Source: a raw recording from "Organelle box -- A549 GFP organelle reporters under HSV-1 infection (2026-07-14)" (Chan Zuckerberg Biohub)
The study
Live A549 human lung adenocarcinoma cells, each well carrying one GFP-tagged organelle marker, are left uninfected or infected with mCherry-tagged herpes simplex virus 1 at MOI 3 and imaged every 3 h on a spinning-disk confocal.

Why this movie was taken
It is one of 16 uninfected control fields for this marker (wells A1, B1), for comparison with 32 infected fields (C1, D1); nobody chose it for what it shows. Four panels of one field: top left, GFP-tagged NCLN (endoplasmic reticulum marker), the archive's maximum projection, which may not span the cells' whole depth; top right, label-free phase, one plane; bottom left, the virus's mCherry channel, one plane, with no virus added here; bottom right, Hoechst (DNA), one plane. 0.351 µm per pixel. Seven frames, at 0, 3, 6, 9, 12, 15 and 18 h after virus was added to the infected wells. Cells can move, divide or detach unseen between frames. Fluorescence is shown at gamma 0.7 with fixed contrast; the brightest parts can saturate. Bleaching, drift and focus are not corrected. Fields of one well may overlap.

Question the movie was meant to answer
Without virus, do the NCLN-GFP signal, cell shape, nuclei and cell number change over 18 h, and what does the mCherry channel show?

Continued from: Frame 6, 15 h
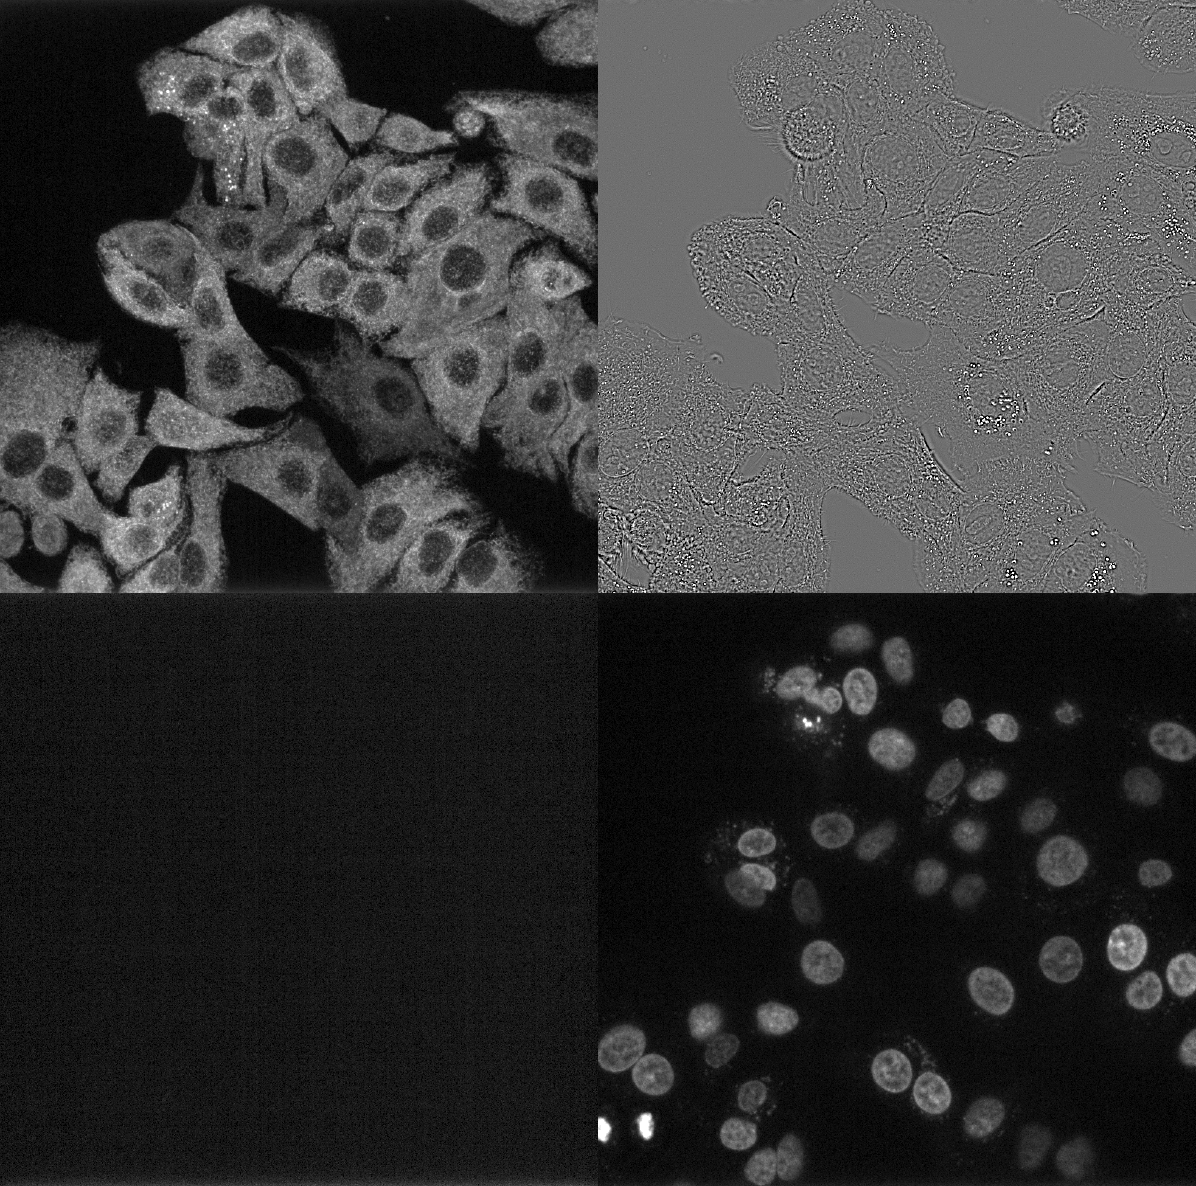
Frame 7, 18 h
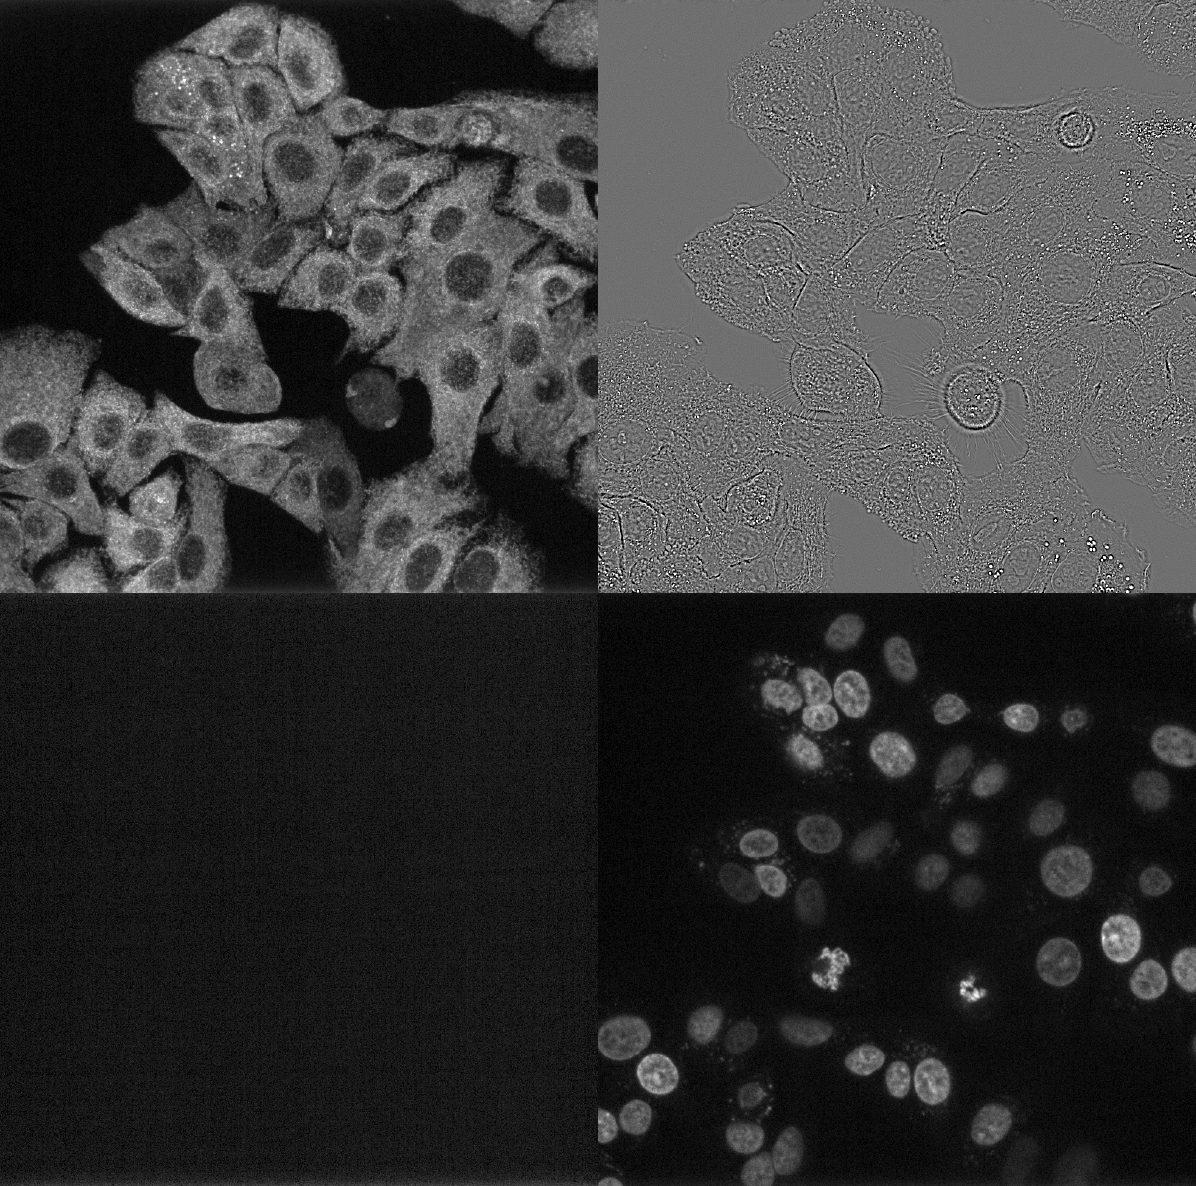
The uninfected culture is still dividing at the last time point, with two cells now entering mitosis. The droplet-ringed central cell has rounded up, leaving radial retraction fibres where it had spread. Its chromatin is clumped, and NCLN fills it without a nuclear hole, as expected once the envelope breaks down, so it is apparently in prometaphase; two brighter NCLN patches at its edge are unexplained. A neighbour across the gap has withdrawn its tail and holds condensed, tangled chromosomes. It is less rounded and keeps an NCLN-poor centre, so it may be slightly earlier, in late prophase or early prometaphase.

The lower-left telophase pair has rebuilt nuclei, and a cell in the lower central group has given way to two smaller ones. In the upper island, the cell rounded at 15 h is gone without a visible corpse, and the island holds an extra intact nucleus, so that cell most likely completed mitosis.

The older corpse now lies within continuous NCLN signal, making engulfment more plausible, though it could sit on top.

Over 18 h, nuclei rose from about 40 to just over 50, in line with the divisions seen, while interphase cells kept their ER mesh. mCherry remains blank.

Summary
Without virus, these A549 cells keep cycling, and NCLN-GFP follows the ER through each cycle. In interphase, NCLN forms a cytoplasmic mesh and outlines many nuclei, fitting an ER continuous with the nuclear envelope. One telophase pair at 0 h had rebuilt nuclei by 3 h. Between frames, single interphase cells were repeatedly replaced by two compact cells with smaller nuclei, most clearly by 12 h (at least three pairs). Daughters then respread and their nuclei enlarged. Another telophase appeared at 15 h, and a cell that had rounded in the upper island, with retraction fibres and bright chromatin, was followed by an extra intact nucleus at 18 h, so it probably divided too.

At 18 h one cell had rounded up, leaving retraction fibres, with clumped chromatin and no nuclear hole in NCLN, as expected once the envelope breaks down; a less rounded neighbour with condensed chromosomes still had an NCLN-poor centre. Cells migrated, out of the field and probably back in, and cells spread over more of the open substrate. A probable corpse, already a bright body at 0 h, persisted to 18 h while its NCLN-GFP roughly halved after 3 h.

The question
This movie answers partly. Interphase cells kept the NCLN mesh and perinuclear outlines from 0 to 18 h. Median NCLN-GFP per cell area fell about 13%, mostly by 9 h, while cell-covered area grew from about 46% to 65% of the field. Summed signal rose about 23%, close to the rise in nuclei, so spreading could explain the dimming, though bleaching is not excluded. The brightest puncta became fewer after 0 h, which focus could explain. Cells changed shape through spreading, migration and mitotic rounding, without widespread rounding or detachment. Most nuclei stayed smooth interphase ovals; the other forms were mitoses, new daughters or the corpse. Hoechst brightness per nucleus fell nearly 40%, and also fell in three other control fields, so it is not an infection sign. Nuclei rose from about 40 to just over 50, with movement across the field's edges included. mCherry showed no cell signal, although the same channel brightens strongly in an infected field; its faint debris trace was gone by 12 h. One control field cannot show variation between fields or any infection effect.

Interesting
1. Specks of Hoechst signal surround some nuclei, notably in the puncta-rich upper island, from 0 to 18 h, and occur in three other control fields. They could be lysosomal dye, mitochondrial DNA, degraded host DNA or mycoplasma; host DNA spots can mimic mycoplasma (PMC12270630). They share cells with bright NCLN puncta but did not coincide with them spot for spot, a test limited by comparing a projection with one plane. The specks are clear, their identity unknown. Lysosome and mitochondrial dyes, a mycoplasma PCR and Hoechst-free or untagged cells would separate these.

2. Bright NCLN puncta appeared concentrated in one lower-left daughter (12–18 h), suggesting uneven inheritance. Confidence is low to moderate, because division was unseen and focus varies. Imaging every few minutes in 3D, with lysosome and ER-luminal markers, would test inheritance and whether the puncta are ER.

3. Growth looks slow: about 40 to 52 nuclei implies doubling in roughly 47 h, against 23.6 h reported for untreated A549 cells (PMC7781920). About a dozen divisions were inferred in view, enough to account for the rise, so cells leaving the field need not be hiding faster growth. Automated counts in three other control fields rose about 1.2- to 1.5-fold, below the 1.7-fold expected. Light, Hoechst, the tag or recent plating could be slowing the cycle. Confidence is moderate, because overlapping nuclei make counts approximate. Endpoint counts in unimaged and Hoechst-free wells, plus all 16 control fields, would test it.

